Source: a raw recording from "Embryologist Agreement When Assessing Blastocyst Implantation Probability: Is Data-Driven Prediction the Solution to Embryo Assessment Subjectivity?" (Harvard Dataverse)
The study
Embryologists and a computer model graded videos of human IVF embryos for probability of implantation, and three embryologists also gave morphological scores. The deposit has 143 recordings, each of one embryo, with no treatment or control groups.

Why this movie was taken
It is one of that collection, made to be graded, and was not chosen to show a particular event. It shows one living embryo in a round microwell of a time-lapse incubator (EmbryoScope-type, inferred). Grey is label-free transmitted light at one focal plane, so there is no fluorescent marker and parts out of focus may be missed; the large ring is the well wall. There are 470 frames about 15 min apart (slightly uneven), from 0.5 h to 117.8 h on the instrument's clock; frame 100 = 25.3 h, 200 = 50.3 h, 300 = 75.3 h, 400 = 100.3 h. Clock zero is probably insemination (inferred). Insemination method, culture conditions, pixel size, grade and outcome are not given. The movie was made from a compressed MP4, shrunk to 360 px, with corner labels blanked, fixed contrast and no registration. Abrupt whole-field changes of position, focus or brightness are probably from the instrument or handling.

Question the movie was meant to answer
How does this embryo's appearance change over the recording, and when, as a basis for grading it?

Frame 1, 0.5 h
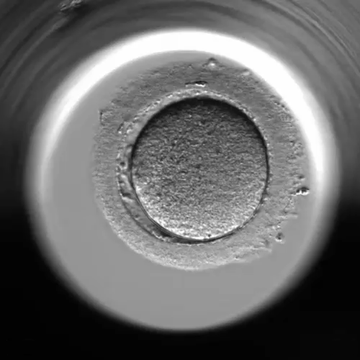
The system is a human egg at the very start of development, still a single cell inside its zona pellucida, the glycoprotein coat that sperm must cross and that later holds the blastomeres together. After sperm entry, the egg normally completes meiosis II and extrudes a second polar body, and the maternal and paternal chromosomes are enclosed in two pronuclei. Cleavage then divides the stored cytoplasm without growth, at first on maternal RNA and protein. The embryo's own genome takes over mainly around the four- to eight-cell stage, before compaction and formation of a blastocyst with inner cell mass and trophectoderm. The recording tests whether this embryo passes those steps, and how promptly and evenly, as a basis for grading.

At 0.5 h the cell is round and undivided, with evenly granular cytoplasm and no visible pronuclei, as expected if clock zero is insemination, because pronuclei usually take several hours to form. Fertilization therefore cannot be confirmed yet. The zona is thick, with a small cleft within it, and the perivitelline space is narrow, widening on one side where it holds granular material. No polar body is clear in this focal plane. The cumulus cells have been stripped away, which at this time probably points to ICSI.

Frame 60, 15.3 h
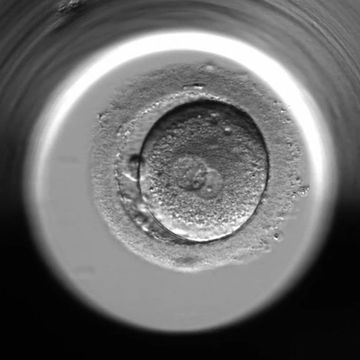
The egg has been fertilized and is now a two-pronuclear zygote, with the parental genomes still in separate envelopes. At 1.5–2.3 h its cortex pushes a protrusion across the perivitelline space, and a distinct round body lies there by about 7 h. This is probably extrusion of the second polar body, marking the end of meiosis II, although the first polar body and fragments lie in the same space. The cell also shrinks by about 3–4% in diameter over those first two hours, which widens the space.

Faint pronuclei appear near the centre at 8 h. Two are visible at 10.3 h, and by 15.3 h they are pressed together, with nucleolar precursor bodies near their interface. In human zygotes, sperm-derived centrosomal microtubules and dynein draw the pronuclei together, and their DNA replicates during this stage. Granular cytoplasm has also drawn inward, leaving a smoother cortical halo by 12.8–15.3 h, probably as microtubules carry organelles toward the pronuclei. Both envelopes persist, so mitosis has not begun.

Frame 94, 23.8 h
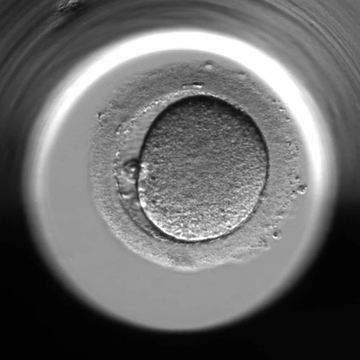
The zygote has entered its first mitosis: both pronuclear envelopes have broken down, and the cell is still undivided at 23.8 h. The pronuclei stay in contact through 19.5 h, one larger than the other, with dark nucleolar material along their interface. Both are still sharply outlined at 20.8 h, blur at 21.0 h and are gone at 21.3 h, a quick end to a long, quiet stage. CDK1–cyclin B probably drives this by phosphorylating lamins and nuclear pore proteins, releasing condensed chromosomes to spindle microtubules. In other human zygotes, each parental set can first assemble its own spindle, but no spindle or chromosomes can be resolved here.

The smooth cortical halo goes first: granular cytoplasm spreads back to the cell edge between about 19.5 and 20.8 h, while both pronuclei are still intact. Interphase microtubules are therefore probably already being remodelled before the envelopes open. This ordered sequence favours true breakdown over the pronuclei leaving focus. The cortex flattens slightly on one side from 21.0 h, then the cell becomes slightly more oval, perhaps from changing cortical tension; no furrow has formed.

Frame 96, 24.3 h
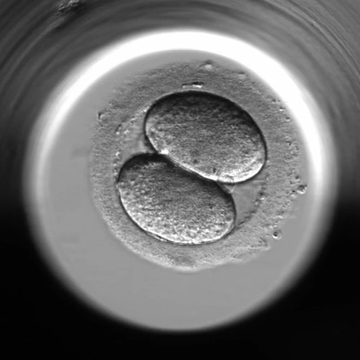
The zygote completes its first visible cleavage in under half an hour, forming two blastomeres. At 23.8 h it is still a single oval cell. By 24.0 h a furrow indents opposite sides, including near the polar body, and cuts across the long axis. By 24.3 h cell borders separate the halves in this plane. After anaphase, spindle signals probably activate RhoA at the equator, where an actin–myosin II ring pulls the cortex inward as new membrane is added. A thin midbody bridge could still connect the cells, unresolved here.

The blastomeres are nearly equal, with no obvious new fragments, and division into two rather than three argues against an overtly multipolar cleavage; it cannot show that chromosomes segregated correctly. Fine strands in the cleft are probably membrane tethers. The polar body is no longer clear, probably displaced out of focus as the cells shifted. Furrowing follows pronuclear breakdown by a little under 3 h, within the usual range for human zygotes, where the mean gap is about 3 h (PMC7365527); daughter nuclei are not yet visible.

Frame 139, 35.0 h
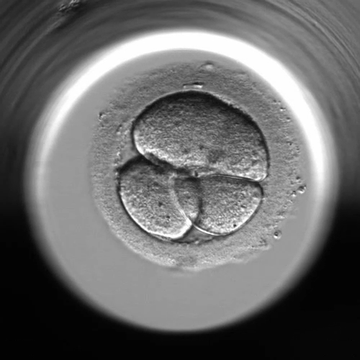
The embryo has passed through a full two-cell interphase and begun its second round of cleavage, with one blastomere dividing ahead of its sister. In the first two hours the new blastomeres slide against each other before their packing settles. Indistinct round areas, probably single nuclei, lie near the contact in both cells by 27.8 h. The one in the blastomere that divides first is clear at 29.5 h, faint at 31.5 h and gone by 33.3 h, when the cytoplasm is evenly granular. That fits nuclear envelope breakdown, though loss of focus could contribute. The blurred contact at 26.0–27.8 h is also a clean line by 33.3 h, perhaps as cortical tension rose on mitotic entry.

This blastomere lengthens and is still undivided at 34.8 h; by 35.0 h it has formed two similar daughters, and the lens between them is probably their overlap, not a fourth cell. Its sister is undivided but broader, perhaps elongating toward its own cleavage. The roughly 11 h since first cleavage fits a normal human cycle and argues against a premature, direct split. A three-cell stage is normal if brief. A probable polar body reappears in the cleft from 27.8 h, supporting its earlier loss as displacement.

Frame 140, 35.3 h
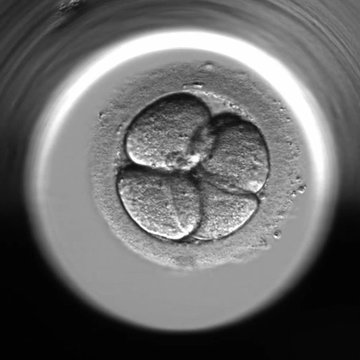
The second blastomere has now cleaved, so the embryo reaches four cells and its second round of division is complete. At 35.0 h this cell was a broad, undivided dome, and 15 minutes later two daughters are separated by a deep notch at the zona side and a boundary running to the embryo's centre. The elongation suspected earlier was therefore probably anaphase stretching, followed by rapid actomyosin furrowing. The retreating cortex opens a pocket of perivitelline space lined with granular material.

The embryo was still two-celled at 34.8 h, so the three-cell stage lasted less than half an hour, showing that the sister cell cycles stayed very closely matched, a feature usually graded favourably. The new daughters look similar in size. The earlier pair has shifted, with one cell overlapping more of the other, so the partly hidden cell's smaller outline need not mean unequal division. Small round bodies near the central junction may be fragments, vesicles or the polar body. No daughter nuclei are resolved yet.

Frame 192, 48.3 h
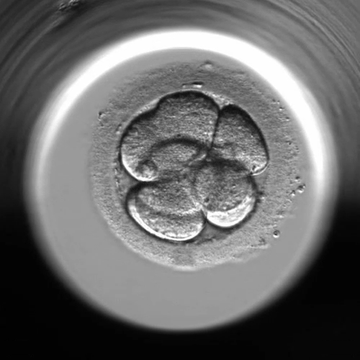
The embryo has finished a long four-cell interphase and entered its third round of cleavage. The four blastomeres stay undivided through about 46.5 h, some 11 h after the four-cell stage began, which fits a complete cycle with DNA replication. They settle early into a more overlapped packing. A small round body with a dark rim, probably a nucleus, shows in one of the later-born cells at 39.5 h. The major wave of embryonic genome activation is expected around this stage in humans but cannot be seen here.

The change then comes fast. At about 47.0 h new boundaries appear within the earlier-born pair, so at least one of these cells has divided while both later-born cells are still whole. One later-born cell lengthens by 48.0 h, and by 48.3 h it has split; its sister, the largest profile, carries a notch that is probably its furrow. The order therefore repeats that of the second round. I estimate at least six cells, perhaps eight, but overlap hides some. Several divisions within about 1.5 h suggest the cycles remain fairly synchronous. A small round body near the central contacts may be a fragment or polar body; fragmentation remains slight.

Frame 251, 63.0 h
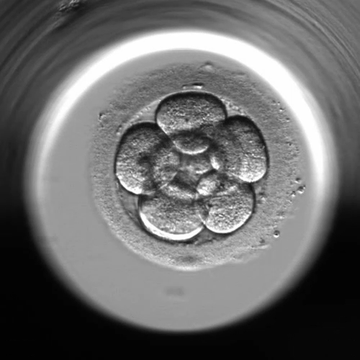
The embryo completes its third round of cleavage and settles into a long interphase, probably at eight cells. By 48.5 h the large notched profile has become two separate blastomeres, so the notch was its furrow closing. Five similar blastomeres now ring the embryo, and further rounded profiles overlap at its centre. About eight fits synchronous divisions, but the hidden cells cannot be counted exactly.

The blastomeres shift slightly until 53.3 h, probably as adhesion and cortical tension settle their packing, then hold nearly the same arrangement to 63.0 h. No further cleavage is evident over about 14 h. This need not be arrest: human eight-cell embryos commonly pause this long while they replicate DNA and rely increasingly on embryonic transcripts, though neither process is visible here.

Outer cells remain rounded with deep notches between them, so E-cadherin adhesion and actomyosin tension have not yet produced compaction. Little fragmentation is apparent.

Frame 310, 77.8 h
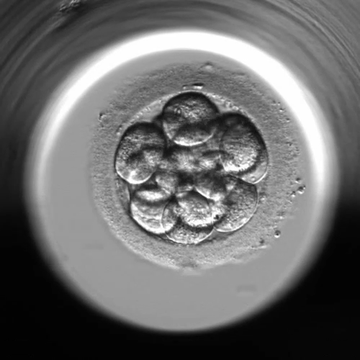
The embryo has ended its long eight-cell pause and entered a fourth round of cleavage. The blastomeres hold nearly the same packing through 68.0 h and only shift and overlap at 70.5 h. At 71.3–71.8 h the first cells change shape and one lower cell narrows into smaller profiles. By 72.8 h new boundaries also cross the side next to the lower cells; more appear from 74.3 h, then change slows after about 75.8 h. I estimate 12 to 16 cells at 77.8 h, but overlap prevents a true count.

Resumed division argues against the arrest left open earlier. The roughly 23 h pause is compatible with a human eight-cell stage; continuing probably depends on embryonic transcripts. Divisions spread over about 4 h, so the cells are less synchronous than in the third round.

Small profiles at the centre could be inner daughters, which would be early inner-cell-mass candidates, or outer cells seen through the stack. Deep notches and distinct borders persist, so compaction has not clearly begun. Little fragmentation is obvious, though small fragments could hide among the cells.

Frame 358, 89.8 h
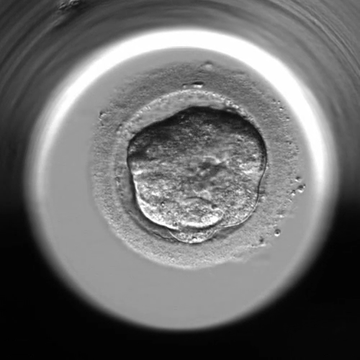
The embryo has compacted: its separate blastomeres have drawn together into a morula. Packing barely changes through 81.8 h. The cell nearest the widening perivitelline space starts to flatten against its neighbours at 83.8–85.8 h, and by 87.8 h notches are shallower and contacts longer across that side. Most of the change then falls within about an hour: borders are still distinct at 88.8 h, but by 89.8 h the outline is nearly smooth, individual borders are hard to trace, and the mass has pulled away from the zona.

Work on human embryos points to rising actomyosin tension at the cell–medium surface as the main force, with E-cadherin holding contacts together. Flattening probably also supports the apical polarity and tight junctions needed for trophectoderm. Borders fade because closely apposed membranes refract less, not because cells fused.

One small lobe stays outside the smooth edge, where an outer cell sat earlier; it is probably a late-joining or excluded blastomere, though a fragment is possible. Compaction at about 88–90 h is within the normal range. No cavity is evident.

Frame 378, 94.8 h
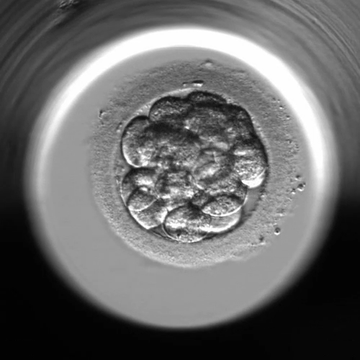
The morula has loosened again, as its cells probably enter a fifth round of cleavage. It stays smooth at 90.5 h, but at 91.0–91.3 h one outer cell rounds up and bulges into the perivitelline space, and by 91.5 h it has divided into two similar daughters. Loosening spreads slowly until 93.0 h, then quickly: by 94.0 h deep notches separate many smaller cells, and at 94.8 h the mass again nearly fills the zona. I estimate 20 or more cells, though overlap prevents a count.

Mitotic cells raise their cortical tension and round up, which can outcompete adhesion and temporarily shorten contacts. The one division seen at the start of the loosening, the smaller profiles and the roughly 19–20 h since the fourth round fit this better than degeneration; cell borders look intact and no lysis is evident. Whether every cell that loosened was dividing cannot be told. Compaction at 89.8 h was therefore not lasting, and the cells must probably re-adhere and seal before a blastocoel can hold fluid. No cavity is evident, and the earlier outlying lobe can no longer be followed.

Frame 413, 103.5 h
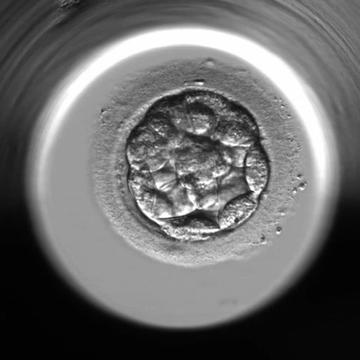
The embryo has recompacted and begun to cavitate, becoming an early blastocyst. Its cells are still lobed at 96.3 h, but by 97.8 h they have drawn into a smooth morula with few visible borders and a gap from the zona. This quick return supports mitotic rounding, not degeneration, as the cause of the loosening.

A round, sharply rimmed profile appears near one side at 98.0–98.3 h and persists for hours. It could be a small lumen or a vacuole, but its granular interior at first favours a rounded cell. By 100.5 h clear spaces separate cells on the opposite side. The spaces enlarge and seem to join by 103.5 h, crossed by thin strands, probably stretched cell contacts. Outer cells probably seal with tight junctions while Na⁺/K⁺-ATPase draws water inward; in mouse embryos, many microlumens form by prising contacts apart, then merge (PMC8445475).

Several outer cells flatten into probable trophectoderm. The central cluster may include inner-cell-mass precursors, though overlap leaves this uncertain. The embryo widens toward the zona, which is not yet clearly thinned.

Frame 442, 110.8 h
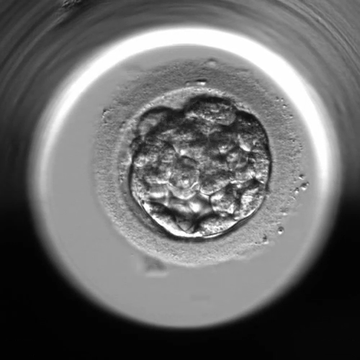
The early blastocyst first expanded its cavity, then lost much of it in two steps, probably by leakage as its outer cells entered a sixth round of division. By 106.0 h the spaces have largely merged, with fewer strands across them, leaving a granular cluster projecting into the fluid. This cluster is a stronger inner-cell-mass candidate than before. Flattened wall cells remain on one side, but neighbours bulge inward from about 105.8 h, and by 106.5 h they form a group of rounded profiles, perhaps cells rounding for mitosis.

Between 106.5 and 107.3 h the cavity shrinks and part of the wall draws away from the zona. The embryo then recovers: at 108.5–109.0 h clear spaces reopen on another side and the outer layer again nearly meets the zona. From about 109.5 h it shrinks a second time, and by 110.3–110.8 h many smaller profiles crowd it, leaving fluid only in small pockets. In mouse blastocysts, mitotic rounding can weaken tight junctions and release fluid; here rotation could exaggerate the loss.

At 110.8 h a pale lobe protrudes into the perivitelline space, perhaps a rounded cell or bleb. Cells look largely intact, and the refilling between the two losses favours partial collapse over degeneration. The zona remains thick, so expansion has not been sustained.

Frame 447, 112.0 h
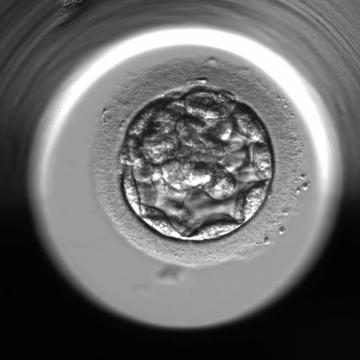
The blastocyst is refilling its cavity, which supports partial collapse rather than degeneration at 110.8 h. Fluid was then confined mainly to one side; at 111.3 h clear space opens along the adjoining wall, and by 112.0 h the spaces have enlarged around much of the central cell mass, crossed by thin strands that are probably stretched cell contacts. The outer cells have probably restored their tight junctions after division, so Na⁺/K⁺-ATPase-driven water entry again outpaces leakage.

As pressure rises, the outer layer rounds out and closes most of the perivitelline gap. The pale lobe is drawn into this outline by about 111.3–111.5 h, so it was more likely an outer cell than a detached fragment. Wall cells now form low domes bulging into the fluid, a probable trophectoderm not yet stretched thin. The central mass pulls clear of them but still contains rounded cells, so its inner-cell-mass identity remains provisional. The zona is still thick.

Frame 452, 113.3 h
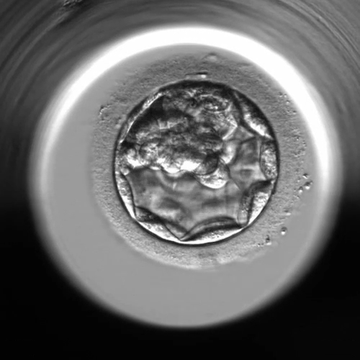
The blastocyst keeps refilling and now begins to expand, a sign that its outer epithelium is holding fluid again. The embryo widens steadily by about 6% in 1.3 h, roughly one-fifth more volume if it is near-spherical. The last indentations along its edge smooth out by about 112.8 h, pressing the outer layer against the zona, which looks slightly thinner and is probably starting to stretch.

Fluid pressure also stretches the wall cells. The wall behind the central mass becomes a long, thin sheet from 112.5 h, with a dark gap opening beneath it, while cells across the cavity remain low domes, only slightly flatter. Trophectoderm is therefore probably spreading unevenly.

The central mass gathers into a denser cluster with fewer traceable borders, probably through adhesion and cortical tension, which strengthens the inner-cell-mass reading. One rounded cell still projects into the fluid, and fine threads probably mark remaining contacts being pulled apart. Overlap could still hide wall cells within the cluster.

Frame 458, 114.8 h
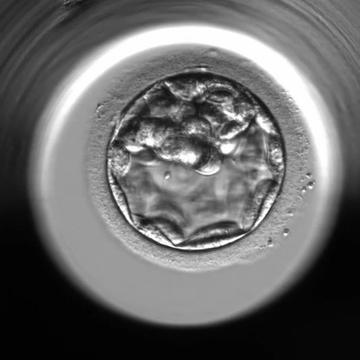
The blastocyst's expansion speeds up, so fluid entry now clearly exceeds leakage. The embryo widens by about 8% in 1.5 h, roughly a quarter more volume if near-spherical. The zona is visibly yielding: it thins by about a tenth, and its outer edge moves outward, which confirms the stretching suspected earlier.

The central mass, carried with the wall it is attached to, draws back from the enlarging cavity. From 114.0 h it opens into distinct rounded cells with gaps between them, and the projecting cell is pulled closer in. Its denser look at 113.3 h was therefore not lasting tightening, and overlap or focus may have contributed; its inner-cell-mass identity stays probable, but some of these cells may be wall trophectoderm. A short thread at its cavity face gives way to a small bead by 114.5–114.8 h, probably a swelling on a membrane tether that is being stretched too thin to see clearly; a broken, recoiled tether is possible.

Most wall cells lengthen slightly but remain low domes, so the trophectoderm is still few-celled and incompletely spread.

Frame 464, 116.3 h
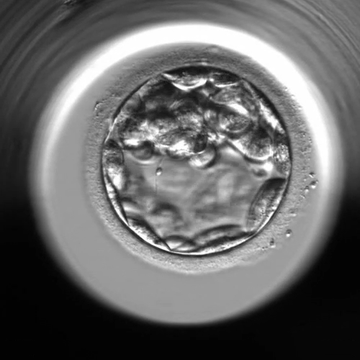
The blastocyst keeps expanding without another collapse, so its outer epithelium is still sealed well enough to hold the fluid it pumps in. It widens by roughly 6% in 1.5 h, about a fifth more volume if near-spherical, while the zona thins further.

The cells at the cavity roof rearrange as it stretches. A tongue of cells that projected into the fluid at 114.8–115.3 h swings toward the side wall, and by 115.8–116.3 h a granular cell reaches it, making the roof a broader cap. Distinct oval profiles within this cap, probably individual cells, argue against a tightly compacted inner cell mass; some may be wall trophectoderm.

A small dome appears between two wall cells from 115.0 h, either a new daughter or a cell turned into focus; no division is resolved.

Thin threads now join the bead to the central mass and run on across the cavity, which supports a stretched membrane strand still holding rather than a broken one.

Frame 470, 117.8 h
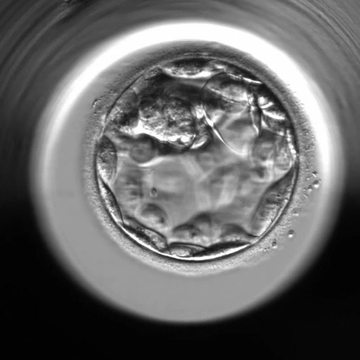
The blastocyst ends the recording still expanding and unhatched, as a separate fluid pocket probably opens into its main cavity. It widens by about 6–7% in 1.5 h and the zona thins further, so the outer epithelium is still holding fluid.

The broad roof seen at 116.3 h did not last. Beside the granular cluster, cells spread apart at 116.8 h around a thin-walled sphere, sharply round by 117.0–117.5 h, as expected under internal pressure. By 117.8 h its outline has broken into arcs and taut strands. It was probably a lumen enclosed by stretched cells that gave way; a swollen cell that burst is possible. The embryo did not shrink, so any release was probably inward.

The remaining cluster is narrower and denser, a clearer but still provisional inner cell mass. More low domes line the opposite wall from 117.3 h, perhaps new daughters or cells turned into focus; the trophectoderm remains unevenly spread.

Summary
A fertilized human egg divides its stored cytoplasm, then its cells adhere, seal into an epithelium and pump fluid to form a blastocyst. A probable second polar body budded at 1.5–2.3 h. Two pronuclei were visible by 10.3 h and gone at 21.3 h; cleavage gave two cells at 24.3 h, three at 35.0 h and four at 35.3 h. A third round ran from about 47.0 to 48.5 h, giving probably eight cells, which paused until about 71.5 h. After a fourth round (about 71.5–75.8 h), the cells compacted by 89.8 h. They loosened at 91.0–94.8 h, probably during a fifth round, and recompacted by 97.8 h. Fluid spaces opened by 100.5 h and largely merged by 106.0 h. The cavity partly collapsed at 106.5–107.3 h, partly refilled by 109 h, shrank again by 110.8 h, then refilled. From 112.0 to 117.8 h the blastocyst widened by about 30%, slightly more than doubling its volume if near-spherical, and its zona thinned by roughly 40%. Sustained expansion implies ion-driven water entry exceeding leakage, although pumps and junctions were not seen. It ended unhatched, with a provisional inner cell mass and uneven trophectoderm.

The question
The movie answers partly. It shows clearly how and when appearance changed: one cell (0.5 h), a three-cell stage of under half an hour (35.0 h), compaction (89.8 h), refilling after partial collapse (112.0 h) and an expanded blastocyst (117.8 h). Favourable features are two pronuclei, near-equal early divisions, closely matched second- and third-round timing, little visible fragmentation and an expanded cavity by 118 h. Less favourable or uncertain are the transient loosening, the two-step collapse, a loosely defined inner cell mass and few, domed trophectoderm cells. One focal plane prevents reliable late cell counts and tissue grades. Chromosome content and implantation potential cannot be read from it, and no outcome is given.

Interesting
1. Compaction reversed, then returned within about 8 h (89.8–97.8 h). It began as one outer cell rounded up, bulged out and divided (91.0–91.5 h), so mitotic rounding may have temporarily outcompeted adhesion. The reversal and that first division are clear; mitosis as the cause of the whole loosening is only probable. Two other recordings of the deposit, sampled about hourly, show no comparably complete loosening. Live DNA and membrane imaging in donated research embryos could show whether loosening follows mitosis cell by cell.

2. The cavity shrank at 106.5–107.3 h as wall cells bulged inward, partly refilled, then shrank again by 110.8 h as smaller profiles crowded the embryo. Dividing trophectoderm may have leaked. Fluid loss is likely, its link to division moderate to weak, and rotation may exaggerate it. Another recording (SRYH_827) also shrinks between about 110 and 113 h. Focal stacks, fluorescent dextran and junction imaging could locate leaks; comparing all the deposit's recordings could test whether collapses coincide with divisions.

3. A thin-walled sphere formed beside the cell cluster at 116.8–117.5 h, then broke into arcs and strands by 117.8 h. It could be a late secondary lumen joining the cavity, or a swollen, bursting cell. I favour a lumen, with low to moderate confidence. Three-dimensional membrane imaging with a fluid tracer and a viability dye would distinguish these.

